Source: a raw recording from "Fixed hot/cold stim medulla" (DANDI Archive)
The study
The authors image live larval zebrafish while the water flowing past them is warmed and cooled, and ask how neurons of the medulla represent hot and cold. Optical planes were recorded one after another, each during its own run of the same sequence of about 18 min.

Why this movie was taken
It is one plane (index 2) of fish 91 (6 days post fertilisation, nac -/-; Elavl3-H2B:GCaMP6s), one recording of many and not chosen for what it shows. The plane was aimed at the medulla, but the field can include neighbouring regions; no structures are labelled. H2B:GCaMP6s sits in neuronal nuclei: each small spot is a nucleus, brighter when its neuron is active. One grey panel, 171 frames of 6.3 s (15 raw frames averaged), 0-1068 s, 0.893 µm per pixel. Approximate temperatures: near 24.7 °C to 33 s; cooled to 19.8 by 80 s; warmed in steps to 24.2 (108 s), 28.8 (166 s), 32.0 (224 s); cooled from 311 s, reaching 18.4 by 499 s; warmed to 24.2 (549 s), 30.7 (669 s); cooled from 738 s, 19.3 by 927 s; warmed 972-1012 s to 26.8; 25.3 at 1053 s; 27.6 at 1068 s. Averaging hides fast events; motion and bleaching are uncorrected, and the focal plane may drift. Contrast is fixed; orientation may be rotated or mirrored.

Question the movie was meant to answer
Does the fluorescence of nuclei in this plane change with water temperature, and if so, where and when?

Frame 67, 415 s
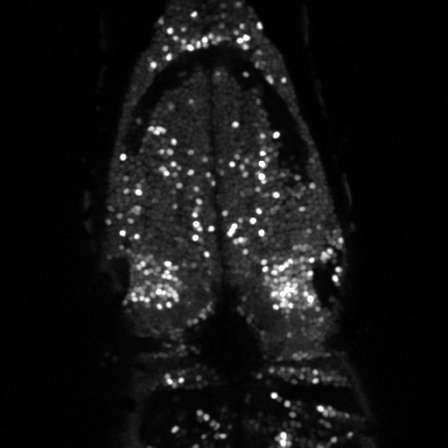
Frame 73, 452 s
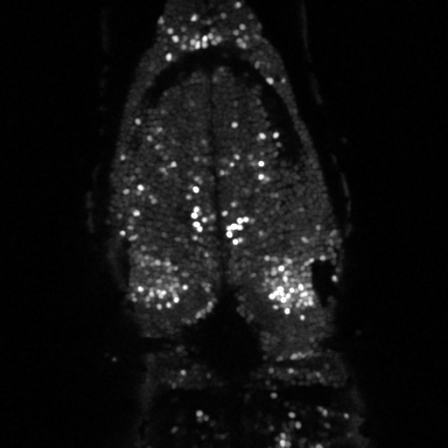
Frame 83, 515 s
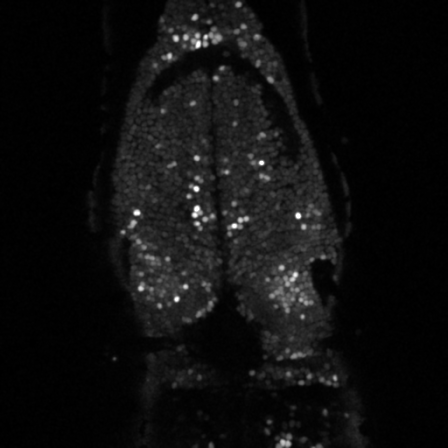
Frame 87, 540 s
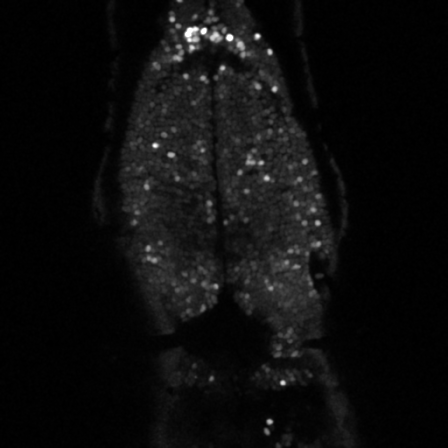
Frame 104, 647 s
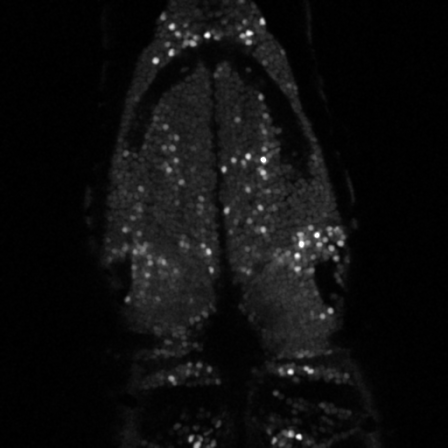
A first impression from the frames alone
Paramedian cold cells switch off on rewarming at temperatures where they were still switching on during cooling. Seen: in the second cooling the paramedian cells are still being recruited at 408-415 s, near 20-21 °C. In the third they are strongly bright at 911 s, near 21 °C. On rewarming, the same-looking nuclei have lost about half their brightness by 515 s and 986 s, when linear interpolation of the stated temperatures puts the water only around 20-22 °C. Known: slow nuclear calcium and thermal lag of the tissue should both make the fluorescence fall late, at a warmer temperature than the rise. Inference: a pure cold threshold predicts the opposite order, so warming itself may actively suppress these cells, for example through inhibition from warming-sensitive neurons. They would then combine cold level with a veto by rising temperature. The notes treat them simply as cold holders.

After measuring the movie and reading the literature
Cold cells' switching temperature depends on recent temperatures
In three zebrafish larvae, 112 of 121 cold-active cells switched off early on rewarming, relative to where they had switched on, more after a long cold spell than after a brief dip; what causes this was not tested, and in the midline group the first reader named it held in only 6 of 10 cells.

Tests that could not be run come first. Nothing here tests inhibition, no temperature measured at the fish is available, and hold length cannot be separated from starting temperature. The cause therefore stays open.

The first reader saw paramedian cold nuclei fade on rewarming while the water was as cold as when they had been lighting up, and proposed a veto by rising temperature. The fading is real. Brightness is level to about 503 s and falls roughly fourfold in 25 s. At a matched depth, 21 bright nuclei are at 0.36 of their held-cold level at 521 s while dim neighbours are at 0.84.

The early switch-off is weak in that group. Ten nuclei followed through three colds give off minus on of +1.26, -0.68 and +0.9 °C, with 4, 6 and 4 of 10 negative. Other selections give second-cold values from +0.36 (9/20 negative) to -1.80 °C (4/5). The first cold, not used by the reader, goes the other way.

What holds widely is the dependence on history. Among 121 cold-active cells in six movies of three fish, 112 show a larger off-minus-on difference in the brief first cold than in the long second one, and 107 switch off cooler than on in the second. Cells from one fish are not independent, and four movies are fish 91. The full order first > third > second holds in 76/121. Matching depth in the first two colds leaves 39/41, and unsaturated cells 66/71. In this movie few cells are depth-matched, 6 of 31.

A slowly adapting reference, or two-way sensitivity to rate, is my best reading at about 50%. Onset also moves warmer in 100/121 cells, which a veto on switching off does not explain. But in the paramedian group only 5/10 do so, while 10/10 switch off cooler, so a veto remains open there at about 15%. Fits do not separate rate from adaptation, their lags are odd, and the plateau does not sag as simple adaptation predicts.

Could processing make this? Each frame averages 6.3 s, about 0.9-1.6 °C on rewarming, and temperatures are straight lines between rounded knots. Random 5 s knot error leaves first > second in at least 92% of draws per movie, but third > second in only 59% in other5. A systematic label error differing between ramps could still produce much of it; I give that 25%. Display clipping and gamma do not reverse the order in unsaturated cells.

The nearest paper I opened, on mouse lamina I cold cells (PMC8374708), already reports decline in steady cold and near-complete return on rewarming within range. What is left is a zebrafish medullary case with shifting on and off points in the same cells. No source article was found.

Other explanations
(a) Warming actively silences the paramedian cells (first reader): about 15%. No test of inhibition is possible here. For: fading starts within the first 1-2 °C of rewarming; in the paramedian group offset shifts (10/10) without a consistent onset shift (5/10). Against: first and second rewarmings have similar speed (0.16 and 0.14 °C/s) yet differ, and the third is fastest (0.25 °C/s) but not strongest; the veto fit leaves -6.5 s at second-cold onset (all cold cells). In the paramedian group the speed argument rests on 6/10 (first > second) and 8/10 (third > second) cells.
(b) Temperature label trails or misstates the water at the fish: about 25% as main cause, likely a contributor. For: this file's second rewarming knot is 510 s, most sister runs 498-501 s; image texture starts drifting back near frame 81 (503 s). Against: lag needed for all cells here is 0, 14.5 and 4.0 s in the three colds, so a single lag does not fit; 5 s random knot error rarely removes first > second. A systematic, differing error per ramp is not excluded.
(c) Focus drift: under 10% for the second fade; a real contributor to onset times and to the first cold in this movie (median on-off texture correlation 0.33).
(d) Indicator decay: wrong sign for an early off; it would help the first cold look normal but is the same in all colds.
(e) Saturation: unsaturated cells keep first > second, 66/71. Bleaching: cells are bright again in the third cold.

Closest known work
NEAREST OPENED: PMC8374708 (passages), mouse lamina I projection neurons imaged in vivo. Same: second-order cold cells whose responses decline in stable cold and return almost to baseline even when the ramp lies within their response range. Differs: mouse spinal cord, ramps 0.2-8 °C/s, adaptation in seconds, response set mainly by end temperature.
LEFT AS NEW: zebrafish medulla, slow ramps, and on and off temperatures that shift between successive colds in the same cells.
PMC4851551 (passages): fly larval cool cells rise on cooling and fall on warming between about 14 and 20 °C.
PMC4843090 (passages): review; insect cold receptors excited by cooling, inhibited by warming, so such behaviour can be peripheral.
PMC10624821 (passages): fly thermosensory projection neurons ranging from non-adapting to fast-adapting, with an adaptation model.
PMC7468449 (keywords): only a reference to a dynamic set point for TRPM8 adaptation (Brenner 2014), not read.
Silence of mammalian cold fibres on warming is recalled, not checked.

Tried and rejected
A first nucleus set mixed in cells brought in by drift, giving late onsets (median 19.4 °C); replaced by cells followed through all three colds. Fits in °C were dropped because subtracting the baseline shrinks the scale; refitted in seconds, the adaptation advantage over rate vanished. Crossing levels of 30 and 70% keep first > second in every movie except other5 at 70% (0/2). Depth as an exact thermometer was rejected, since depth has its own lag. Not runnable: test of inhibition, measured temperature at the fish, equal rewarming after varied holds, cell identity.

